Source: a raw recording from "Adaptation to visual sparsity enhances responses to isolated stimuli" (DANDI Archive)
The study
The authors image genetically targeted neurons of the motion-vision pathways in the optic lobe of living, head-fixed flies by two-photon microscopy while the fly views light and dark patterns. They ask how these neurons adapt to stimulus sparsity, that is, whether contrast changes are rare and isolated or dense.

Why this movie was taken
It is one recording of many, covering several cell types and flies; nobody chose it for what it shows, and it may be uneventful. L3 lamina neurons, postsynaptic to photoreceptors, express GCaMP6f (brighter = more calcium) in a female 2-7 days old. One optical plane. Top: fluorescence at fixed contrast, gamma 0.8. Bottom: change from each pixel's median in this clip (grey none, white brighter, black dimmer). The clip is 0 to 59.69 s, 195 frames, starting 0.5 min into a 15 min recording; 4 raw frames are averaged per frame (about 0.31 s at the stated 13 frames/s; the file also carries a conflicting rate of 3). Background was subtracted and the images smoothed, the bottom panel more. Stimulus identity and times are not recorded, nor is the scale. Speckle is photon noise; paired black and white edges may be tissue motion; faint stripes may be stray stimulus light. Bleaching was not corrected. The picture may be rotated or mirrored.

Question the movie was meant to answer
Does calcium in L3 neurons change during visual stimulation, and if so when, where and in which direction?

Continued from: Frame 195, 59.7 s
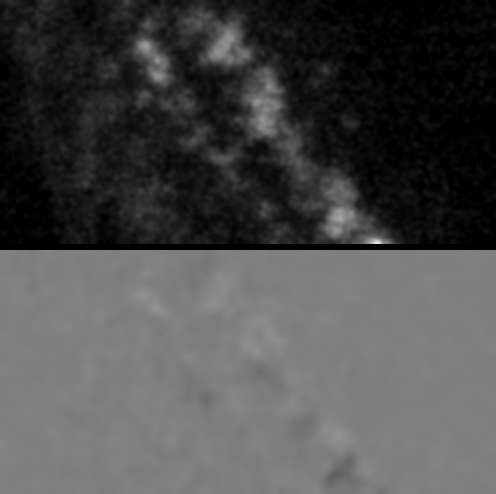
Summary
L3 neurons relay luminance from photoreceptors to the medulla. Light-driven histamine release inhibits them; dimming lifts that inhibition, and calcium enters their terminals. A narrow row here, probably M3 terminals of neighbouring columns, began with raised GCaMP6f that fell to rest by about 4 s. Brief waves then crossed it from about 10.2 and 17.5 s in one order and from 26.8 s in the opposite order, each taking about half a second. At 28.6 s the row rose almost together, stayed high for about 3 s and cleared by 33.2 s. A second, faster reverse wave followed at 37.2-38.2 s, then two in the original order from about 49.8 and 57.2 s. Between events the row rested near its median, with dips of up to about a third of resting fluorescence in mid-row and the resting-bright terminals that neighbouring structures did not share. Dark bars sweeping retinotopic columns in both directions, plus one longer dimming, would probably produce this pattern. The parallel broad band stayed nearly steady, so bleaching or movement cannot explain the large rises.

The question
Mostly yes. Calcium in L3 terminals clearly changes, almost always upward from rest: seven rises began during the clip, and one was already present at 0.0 s. They occurred in the narrow row, with a few attached or nearby processes, and not clearly in the broad band. The frames at 18.5 and 50.5 s show strong rises with the original leading end already fading; that at 27.1 s shows the reverse order, with that end still at rest; those at 33.2 and 59.7 s show the return to rest. Smaller decreases below rest are probably real but unexplained. Stimulus identity and times are missing, but a second fly with the same label (rec_16123938) supports visual drive. Lined up by time since recording start, its row rises about 0.7 s after this one at all three waves where the clips overlap, in the same sequence of two waves one way and one reversed, followed by a longer response in part of the row. Adaptation to sparsity cannot be assessed, although late responses remained strong.

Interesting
1. The same terminals fired in both orders (17.5-18.5 s against 26.8-27.4 s and 37.2-38.2 s). Column order could therefore carry motion direction without L3 being direction-selective. I am confident of the reversal, which the second fly repeats, and less of its cause. Mapping each terminal's receptive field, then sweeping bars at known speeds and directions, would test it.

2. The shared response lasted about 3 s and sagged slowly (28.9-31.7 s), whereas waves passed each terminal in about a second. Response length may follow dimming duration, with slow adaptation; in other work L3 stays active in darkness (PMC8967382). Resting-bright terminals also tended to hold calcium longer, even when a wave reached them first. The differences are clear; the explanations are moderately likely. Dark flashes of varied duration, with voltage imaging alongside calcium, could separate adaptation from calcium handling.

3. The broad band was fluorescent yet almost unresponsive. A similar, little-responding band lies beside the row in two other L3 recordings, so it is probably a regular part of this labelling, either off-target expression or L3 compartments with little calcium entry, rather than columns that happened to lie outside the stimulated field. Anatomical stacks with sparse L3 labelling and full-field dark flashes would distinguish the first two.

